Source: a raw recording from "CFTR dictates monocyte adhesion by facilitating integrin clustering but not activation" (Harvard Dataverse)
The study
The authors ask how CFTR, the channel mutated in cystic fibrosis, affects monocyte adhesion and the integrins involved. Flow-chamber recordings were made on three days, with or without the chemokine CCL2 and with 0, 10 or 50 µM CFTR inhibitor.

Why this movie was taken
It is one of many raw fields collected to compare these conditions, and was not chosen for what it shows. Here there is 50 µM inhibitor (compound and timing not recorded) and no CCL2 (inferred from the folder label). The paper describes a chamber coated with P-selectin and ICAM-1. Monocyte source, shear stress and time since flow began are unknown. Single panel, transmitted light with DIC-like relief; nothing is fluorescent and integrins are not labelled. Dark bands at top and bottom appear to be channel walls. Flow runs right to left (inferred from motion). 200 frames, 0.3 s apart, 0 to 59.7 s, every third raw frame; about 0.97 µm per pixel (inferred), no registration or shading correction. Fast movement between frames may be missed. 'Rolling' names the assay, not each cell's behaviour.

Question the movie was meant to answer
How do monocytes treated with CFTR inhibitor, without CCL2, behave on the coated surface under flow?

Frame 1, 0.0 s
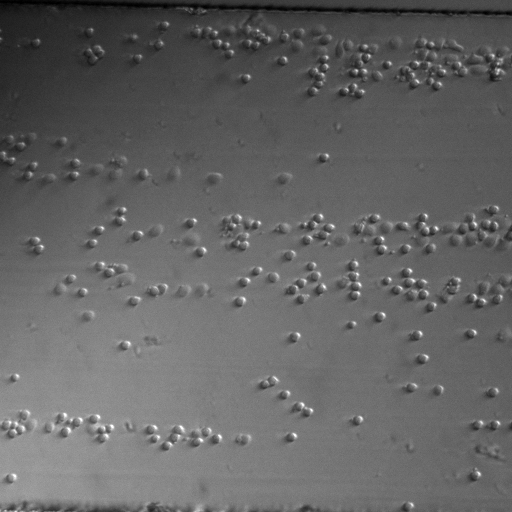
Monocytes are being carried over a surface that imitates inflamed vessel wall. Normally PSGL-1 on a monocyte forms brief bonds with P-selectin, and as the bonds at the rear break and new ones form in front, the cell rolls slowly under shear. ICAM-1 is the ligand for the β2 integrins LFA-1 and Mac-1, which must change shape and cluster to hold a cell still. Chemokines such as CCL2 usually trigger that change. With CCL2 absent, the experiment asks whether inhibiting CFTR alters the balance between rolling, arrest and release; in principle, the channel could influence integrins through ion or signalling changes.

Many monocytes are already on or near the substrate. Most are round and stand out in strong relief, as expected of cells resting on few contacts, while a minority are broad and pale, probably flattened by integrin-supported spreading. Cells crowd into bands running along the flow, with large areas almost empty between them. Patchy ligand could cause this, as could bound cells capturing or slowing others downstream, which leukocytes do through L-selectin and PSGL-1. A single frame cannot separate rolling from arrested cells, and without an untreated field none of this can yet be assigned to the inhibitor.

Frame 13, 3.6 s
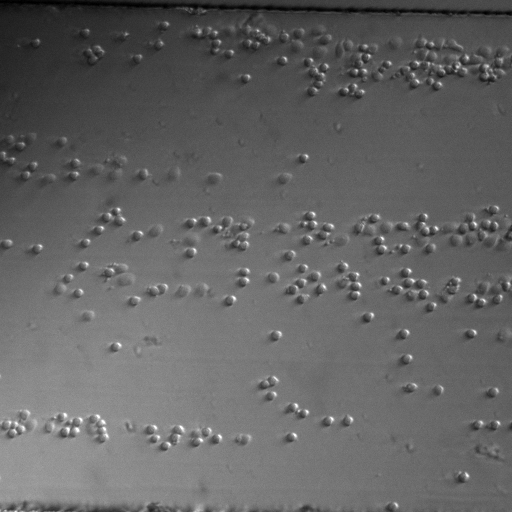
The monocytes split into rolling and held populations, a distinction the first frame could not make. Isolated round cells creep downstream at about 1 to 7 µm/s, most near 3 µm/s. This slow travel fits selectin rolling, probably through PSGL-1 and P-selectin, although rotation is not resolved. Most other cells stay put, including round ones, a touching pair and the broad pale cells. The pale cells' immobility supports integrin-mediated spreading without added CCL2, but several seconds of stillness in a round cell could also be a pause on selectin bonds.

Attachment is still turning over. Around 1.2 s a monocyte from the stream appears against a lone roller; by 1.8 s it is about two cell diameters ahead, and both then roll at similar speed. This supports capture by bound cells, a known behaviour of monocytes that depends on L-selectin and PSGL-1 (PMC6527602), though collision alone could have slowed it. A small, faster cell, moving at about 12 µm/s, vanishes between 1.5 and 1.8 s, probably because its last bonds failed.

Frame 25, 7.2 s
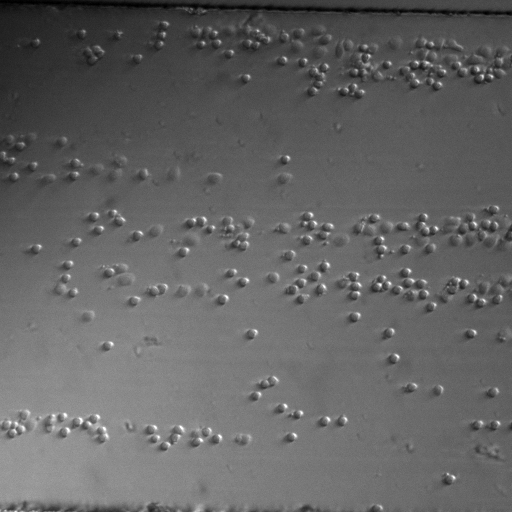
Rolling is uneven, as expected if only a few short-lived bonds hold each monocyte. One isolated roller covers about 7 µm between 3.6 and 4.2 s, then slows to roughly 5 to 6 µm/s. Another, beside the held pair, jumps nearly a cell diameter between 4.2 and 4.8 s before settling back. Probably some P-selectin–PSGL-1 bonds failed together and replacements then braked the cell; in neutrophils rolling on P-selectin, each break of a membrane tether gives such a forward jump (PMC4928115). Bonds and tethers cannot be seen here.

Contact between monocytes also loosens and forms. One cell that had been touching another rolls away while its partner stays, so neighbours can differ in how firmly they are held. Between 6.3 and 6.6 s, about three cells appear together around a previously solitary, nearly stationary monocyte, while the cells just upstream stay in place. This adds support for capture by bound cells, here of several cells at once, though locally dense ligand could also stop them.

The neighbouring pair and pale cells still hold, making stable adhesion more likely, but not proving integrin activation or an inhibitor effect.

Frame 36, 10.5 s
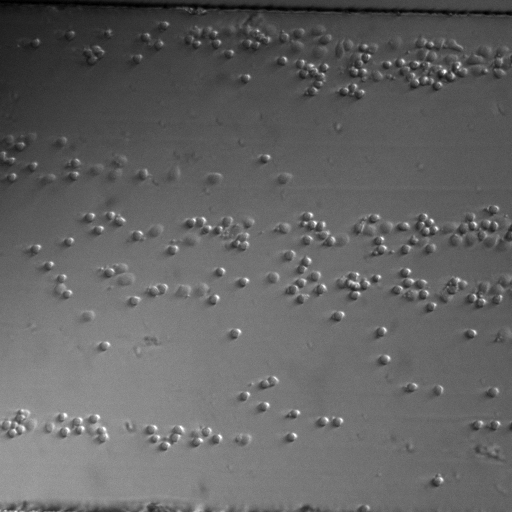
Monocytes that have lodged together can be released together. The cluster of four or five round cells that formed around 6.6 s stays in place only until 8.4 s, then gives way by 9.0 s. Most of its members travel some 10 to 25 µm downstream and pack against a slower group, while monocytes just upstream and one cell at the cluster's original site hold. The cluster's cells were probably sharing load through cell-cell contacts and P-selectin bonds, so losing a few anchors could have passed too much drag to the rest. This weakens brief stillness of a round cell as evidence of integrin arrest, and shows that crowding can grow by piling up of cells already bound, not only by capture from the stream.

Single rollers keep slipping and braking: one cell below the held pair jumps about 8 µm between 7.8 and 8.4 s, then slows to 2 to 3 µm/s, as if new bonds had formed. The held pair and the pale spread cells remain the best candidates for integrin-supported adhesion.

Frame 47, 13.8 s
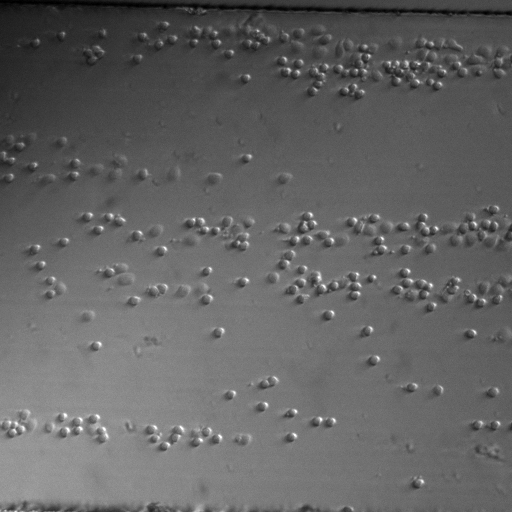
Cell clusters can unravel as well as release together. In one crowd of round monocytes along the central band, flanking cells stay put while inner members slip downstream, most clearly from 11.1 to 12.6 s, and string out to meet the next group. Anchorage therefore differs between touching cells, so shared load does not make a cluster a single unit. The inner cells were probably held by few substrate bonds or mainly by their neighbours.

Nearby, a monocyte slides around a stationary neighbour to its downstream side, at about 10 µm/s as it rounds the cell and about 3 to 4 µm/s once past. Transient cell-cell adhesion, perhaps L-selectin with PSGL-1, could steer it this way, but so could crowding and flow around an obstacle.

Isolated rollers mostly move at 1 to 6 µm/s, whereas a round cell near the held pair shifts only about 2 µm over the interval. The pair itself and the pale cells still hold, strengthening the case for stable adhesion without added CCL2; whether CFTR inhibition matters remains untestable here.

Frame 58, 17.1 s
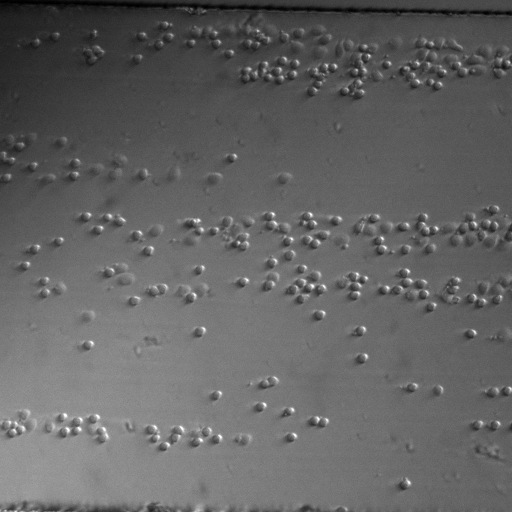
Mass release recurs on a larger scale, and this time the freed monocytes are caught again. In the crowded band nearest one wall, about seven round cells leave a packed group. They are already shifting by 14.4 s and reach four held cells, roughly 95 µm downstream, by 15.6 s. Travelling together at about 60 µm/s on average, and near 100 µm/s in the fastest step, they go some twenty times faster than the isolated rollers and probably kept too few substrate bonds to brake. They pass other bound monocytes without dislodging them.

The group then slows to roughly 25 µm/s, and by 17.1 s spreads around and ahead of the four, which scarcely move. Contact with those cells, new P-selectin bonds, or both could supply the braking. Recapture suggests that release need not disable adhesion, and helps explain how crowding persists within a band.

Isolated rollers keep to about 1 to 6 µm/s, while the held pair and pale cells stay fixed, still consistent with integrin support.

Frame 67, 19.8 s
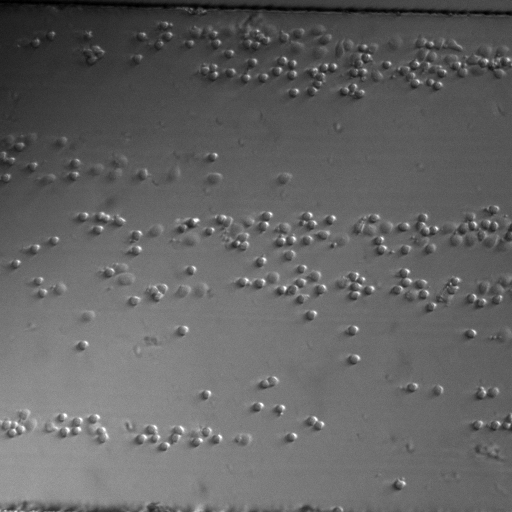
Recaptured monocytes slip again, then brake without held cells ahead. In the band nearest the wall, the leading members of the recaptured group leave cells that stay behind and advance at roughly 20 to 25 µm/s until about 18.3 s. They then slow to around 8 µm/s on substrate where no cell was visible at 17.1 s. This favours new P-selectin–PSGL-1 bonds as the brake, although contacts among the moving cells may help. Their recapture was therefore partial, and anchorage differed between members.

Elsewhere, a round monocyte resting beside broad, pale cells breaks loose between 18.3 and 18.6 s. By 18.9 s it has lodged against two round cells about 30 µm downstream, again consistent with cell-cell capture or a locally sticky patch. The pale cells hold as it leaves, as expected if spreading gives them more integrin-supported contact.

Isolated rollers range from about 1 to 7 µm/s, and the held pair remains fixed.

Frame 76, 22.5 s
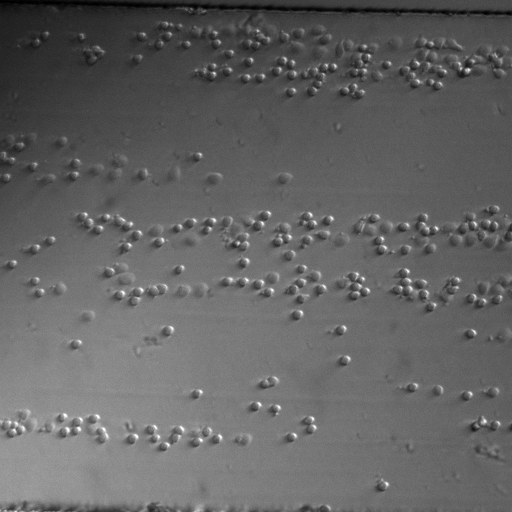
Newly arriving monocytes appear again just downstream of cells already bound, which strengthens the case for capture by bound cells. Around 21.9 s one arrives between two nearly stationary round cells, and by 22.2 s it sits about a cell diameter ahead of them and then advances, probably braked by new P-selectin bonds; the cells upstream are all still in place. Another appears beside a pale, spread cell between 21.0 and 21.6 s, though it may have slipped from neighbouring crowded cells instead of coming from the stream. Locally dense ligand remains an alternative.

Cell-cell contacts also bend without breaking. In one touching pair, the upstream monocyte gradually swings alongside its slower partner, as if they adhere to each other while their substrate bonds yield unequally. A compact clump strings out along the flow by 20.4 s while its rear cells hold. In another pair, one cell rolls off at about 5 µm/s, leaving its partner behind.

Isolated rollers range from about 1 to 6 µm/s, and the held pair remains fixed.

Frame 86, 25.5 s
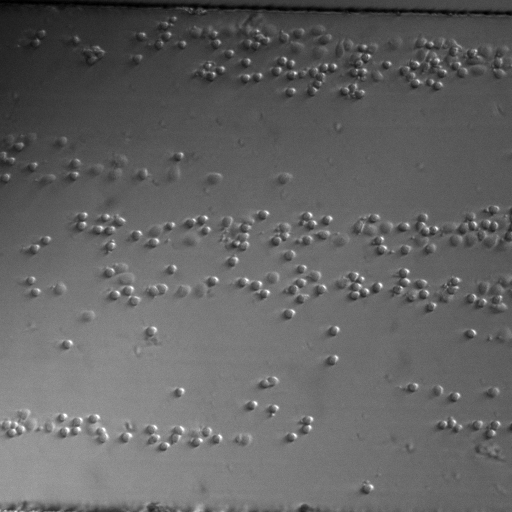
Monocytes leave one group and settle against the next, so traffic within a band seems to proceed partly by short hops between bound neighbours. In the central bands, one round cell rolls about 17 µm at roughly 6 µm/s and packs behind cells that have not moved. Another crosses the gap between two clumps, one losing a member as the next gains one on its upstream side. A third slips away from its neighbours at about 10 µm/s until 23.1 s, then slows to roughly 3 µm/s as it nears two pale spread cells. New P-selectin bonds, local ligand or contact with those cells could brake it.

Below these bands, a small clump slips nearly 30 µm in stages. Its leader covers most of this by 24.0 s and its followers catch up by 24.9 s, and all then nearly stop on substrate with no held cell visible ahead. This again favours rebinding to the surface, at least for some cells.

Isolated rollers range from about 1 to 6 µm/s. The held pair and most pale cells stay put, so stable adhesion persists, with its integrin basis still inferred.

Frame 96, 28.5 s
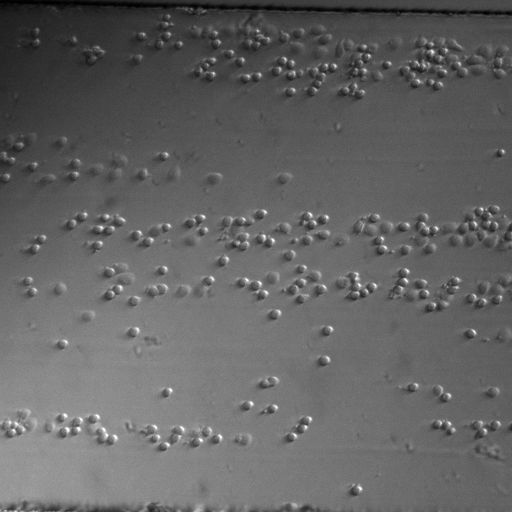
Monocytes keep trading neighbours within the bands, fitting the short-hop pattern described earlier. In the band nearest one wall, a round cell leaves its group, rolls about 14 µm at roughly 5 µm/s and lodges behind the next group. In the opposite wall band, round cells leave the upstream side of a crowd and pack into its core, uncovering elongated pale cells that have not moved. In a lone trio, the middle cell slides off its upstream partner until it bridges the other two, while both outer cells stay put. It was probably held by weaker substrate bonds and guided by cell-cell adhesion.

One nearly stationary monocyte carries a small particle that swings from its flank to its downstream side. The cell may be rotating on its bonds, or the particle may be tethered and shifting alone.

The pale spread cells of the central bands all keep their places, one of them while a small particle settles against it. The held pair also stays fixed, and isolated rollers range from about 1 to 6 µm/s.

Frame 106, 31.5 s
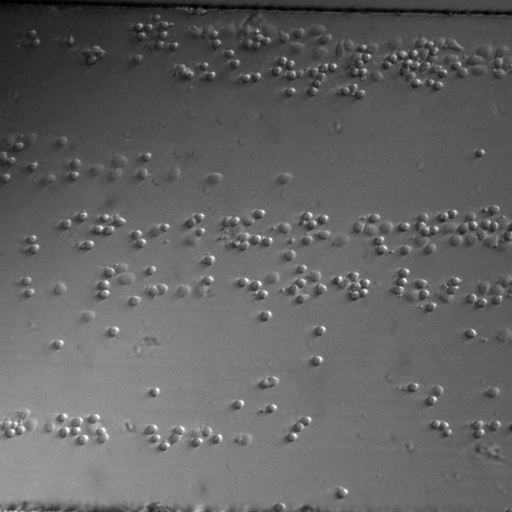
Crowded monocytes are released in bursts again, while the spread cells below them hold. In the upper wall band, round cells shift from a dense crowd by 30.6 s and pack toward a lone cell just downstream; broad, pale cells behind them stay put. In a central band, two round cells also leave a crowd and move downstream in steps, about 35 µm in all, stopping near other cells. Spread cells probably have more integrin-supported contact, whereas round neighbours depend on fewer P-selectin bonds and on each other.

Contact can fail abruptly after seconds of apparent stability. Between 30.6 and 30.9 s, a small group in the opposite wall band loses a member that hops about 18 µm downstream. In a touching pair, one cell swings alongside its partner, as if cell-cell adhesion outlasted its substrate bonds. Elsewhere, a monocyte rolls on past its neighbours at about 4 to 5 µm/s.

Isolated rollers range from about 1 to 7 µm/s. The held pair stays fixed, and its upstream cell has lost some relief since the start, as a flattening cell would.

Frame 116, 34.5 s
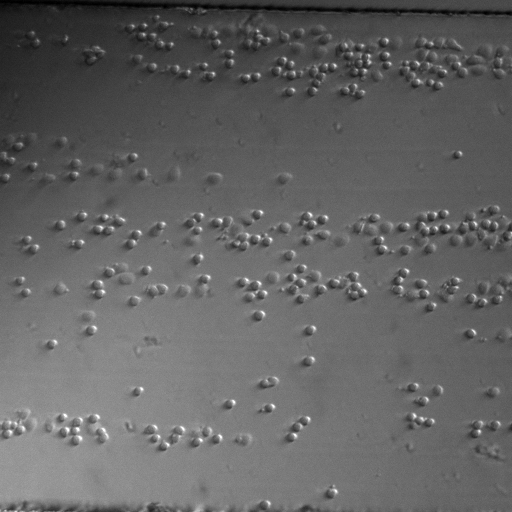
Round monocytes continue to give way in bursts while the spread cells beneath and beside them stay bound. In the upper wall band, several round cells leave the upstream crowd, mostly between 32.1 and 33.0 s, and pack into the next group. Pale cells that they had partly covered now show clearly in the gap. This supports stronger, probably integrin-assisted anchorage of spread cells, whereas the round cells depend more on P-selectin bonds and neighbours.

Small groups show both shared and individual release. In the opposite wall band, a trio slips roughly 20 µm together after 33.6 s, its members still close. A clump farther downstream in the upper wall band instead strings out, one member leading by about 20 µm, as if substrate bonds or contacts yielded unequally.

A round cell also appears beside a central group between 34.2 and 34.5 s, either captured from the stream or arriving from an upstream clump. Isolated rollers range from about 1 to 7 µm/s, and the held pair remains fixed.

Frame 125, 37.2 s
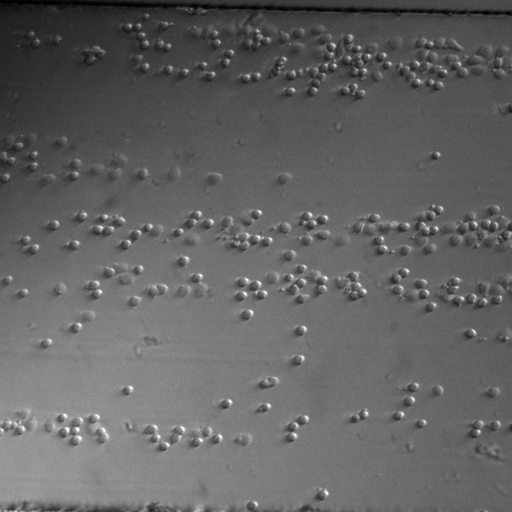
Bond failure again lets a few monocytes jump far ahead of their neighbours. The small group near the opposite wall band has been joined by a fourth round cell by 34.8 s, perhaps from the stream. Three of the four slip about 15 µm together between 35.4 and 36.0 s, leaving one behind. Two of these then break away, covering about 30 µm between 36.6 and 36.9 s, while the others move only a few µm. At roughly 100 µm/s they can have kept few bonds, yet they stop within that time and are still close together, so cell-cell adhesion may have lasted as their P-selectin bonds failed.

A shorter hop shows the opposite phase. In the lower central band, a monocyte moves about 10 µm between 34.8 and 35.1 s, packs behind the next group and then stays, consistent with braking by bound neighbours or rebinding to ligand.

In the upper wall band, round cells also shift downstream and partly cover pale cells that hold, again as expected if spreading adds anchorage. Isolated rollers range from about 1 to 8 µm/s, and the held pair remains fixed.

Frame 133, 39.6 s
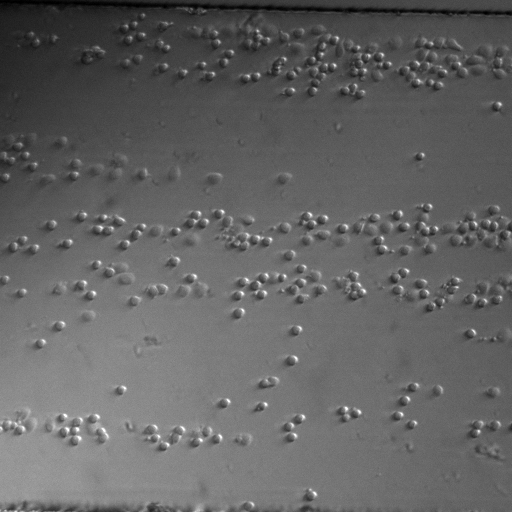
A monocyte joins the pair that had just slipped, making a trio by 37.5 s. The nearby upstream cells are all still present, so this newcomer probably came from the stream. That strengthens the case for capture by bound cells, perhaps via L-selectin and PSGL-1, although a chance collision remains possible. The trio then rolls together at roughly 4 to 5 µm/s while its members rearrange, so the newcomer neither frees nor arrests the pair.

In the central bands, several round cells break loose and brake again. One hops about 20 µm between 37.5 and 38.1 s, then slows to roughly 4 µm/s, consistent with new P-selectin bonds. Another travels about 33 µm by 39.6 s. Pale cells remain where both left, again suggesting firmer, probably integrin-assisted anchorage in spread cells. A third shifts about 10 µm by 38.1 s and packs behind a bound neighbour, but has left again by 39.6 s, so that contact held it only briefly.

Isolated rollers range from about 1 to 7 µm/s, and the held pair stays fixed.

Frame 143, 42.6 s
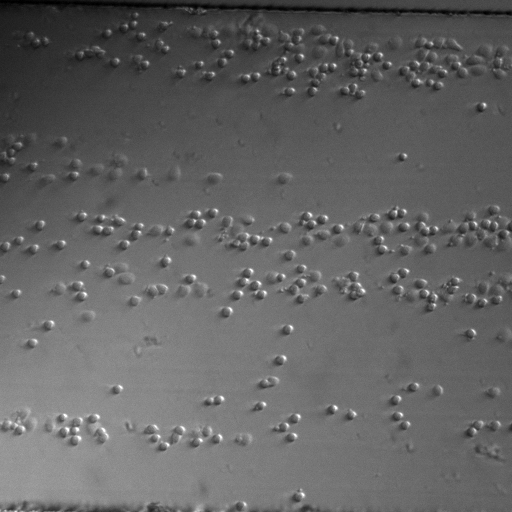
The trio that had rolled together comes apart by 40.2 s, so any bonds between its monocytes were weak or short-lived. Two members stay close and one trails; then, between 41.7 and 42.0 s, the leader disappears while a motion-blurred cell appears about 80 µm downstream. By 42.3 s a second monocyte touches the lone roller there. If this is the same cell, it lost its P-selectin bonds, re-entered fast flow and was recaptured, perhaps through L-selectin and PSGL-1; a fresh cell from the stream could look the same.

Contact also accompanies braking elsewhere. In the upper central band, a monocyte hops about 18 µm by 40.2 s and lodges beside a neighbour. In the lower one, a round cell rolls around bound cells and slows by about 41.7 s. Near the upper wall, several round cells shift downstream, exposing a pale cell that stays put, again consistent with firmer anchorage after spreading.

Isolated rollers range from about 1 to 6 µm/s; the held pair stays fixed.

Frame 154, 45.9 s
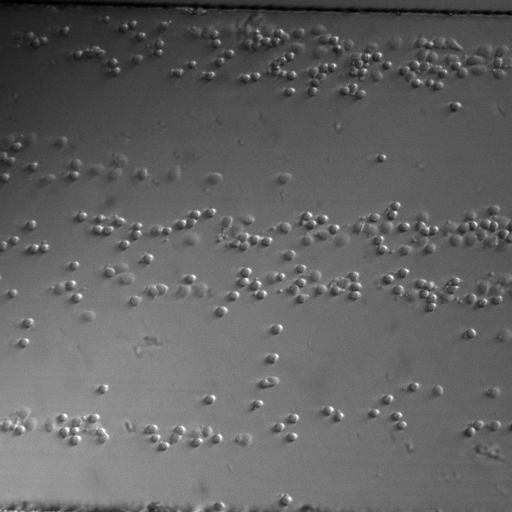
Capture beside a bound or rolling monocyte can be brief. Of the two cells touching at 42.6 s after the trio broke up, the downstream one is gone by 43.2 s, while its partner rolls on at about 3 µm/s. The contact, whether or not L-selectin and PSGL-1 formed it, evidently did not give the lost cell enough P-selectin bonds to stay.

Other attachments last longer. At 44.4 s a monocyte appears against the downstream side of a small, slowly rolling group, and by 44.7 s it is ahead and rolling at roughly 7 µm/s, again consistent with capture near bound cells. In a central band, one cell rolls about 16 µm and packs behind a nearly stationary neighbour. A nearby cluster of four loosens after 44.4 s: one member slips about 10 µm toward the next group while the upper two barely move, so anchorage again differs between touching cells.

Isolated rollers range from about 1 to 8 µm/s. The held pair and most pale cells remain fixed, still consistent with integrin support.

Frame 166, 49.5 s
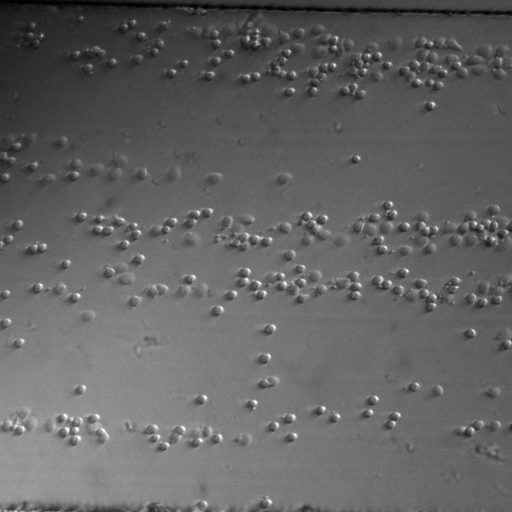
Round monocytes keep riding past more firmly held ones. In the lower central band, one leaves a crowd at about 46 s, passes bound cells and lodges about 45 µm downstream by roughly 47.7 s. Its mean speed, between 25 and 30 µm/s, is well above that of isolated rollers, so it probably kept few P-selectin bonds until contact, local ligand or both braked it. In the upper central band, another waits until about 48.6 s, then moves roughly 15 µm and packs beside bound neighbours.

Spread cells hold through this traffic. Near the upper wall, round cells compact into a cluster by 48.3 s, uncovering a pale cell; farther downstream in the lower central band, a round cell leaves a pale neighbour that stays. This again fits firmer, probably integrin-assisted anchorage. Several round cells in the opposite wall band also scarcely move, so roundness alone does not mean weak attachment.

Isolated rollers range from about 1 to 7 µm/s, and the held pair stays essentially fixed.

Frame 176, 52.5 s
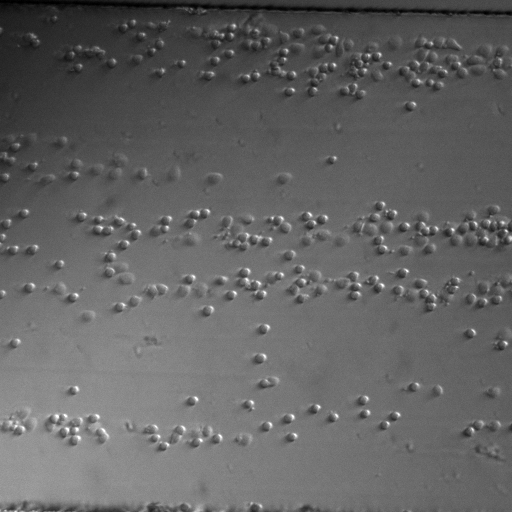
A monocyte rolls past spread cells and lodges beyond them. Below the upper central band it creeps at about 5 µm/s until 50.4 s, then lurches unevenly and settles beside a round held cell about 25 µm downstream. The adjoining pale cells hold throughout. Successive failures of P-selectin bonds probably caused the lurches, and cell contact or local ligand the braking.

Cells also move on from one bound neighbour to the next. Between 51.0 and 51.3 s a monocyte appears beside a nearly stationary round cell and then rolls slowly just downstream of it; as a crowd about 20 µm upstream loses a member at the same moment, this is more likely a hop between neighbours than a fresh capture. Farther downstream, one cell of a touching pair slides past the other around 50.1 s, and by 51.3 s the two are apart, so that contact steered its passage without holding it.

The compact cluster near the upper wall has strung out, with several round cells some 20 µm downstream; its cohesion was temporary. Isolated rollers range from about 1 to 9 µm/s, and the held pair stays essentially fixed.

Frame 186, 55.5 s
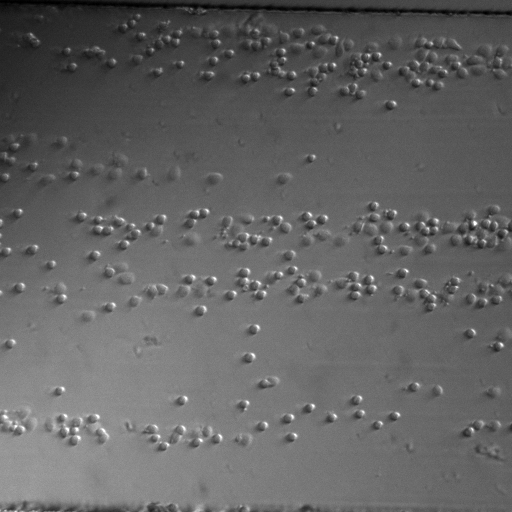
Round monocytes again slide off spread cells that stay bound, so the spread cells may act as temporary platforms as well as anchors. Near the upper wall, about three round cells leave a group and by 55.5 s have probably joined others roughly 45 µm downstream, exposing pale cells that have not moved. In the opposite wall band, two round cells leave a group between 52.5 and 53.4 s and run into the spread cells of the next, about 25 µm on, again exposing a pale cell. Cell-cell bonds, perhaps L-selectin with PSGL-1, probably hold round cells briefly on or beside spread ones, whose own contact seems firmer and integrin-assisted.

Release can also be gradual. A round cell near two pale cells creeps at about 3 µm/s until 54.9 s, then moves at roughly 12 µm/s once clear of its neighbours, probably as its remaining contacts failed.

Isolated rollers range from about 1 to 7 µm/s, and the held pair stays fixed.

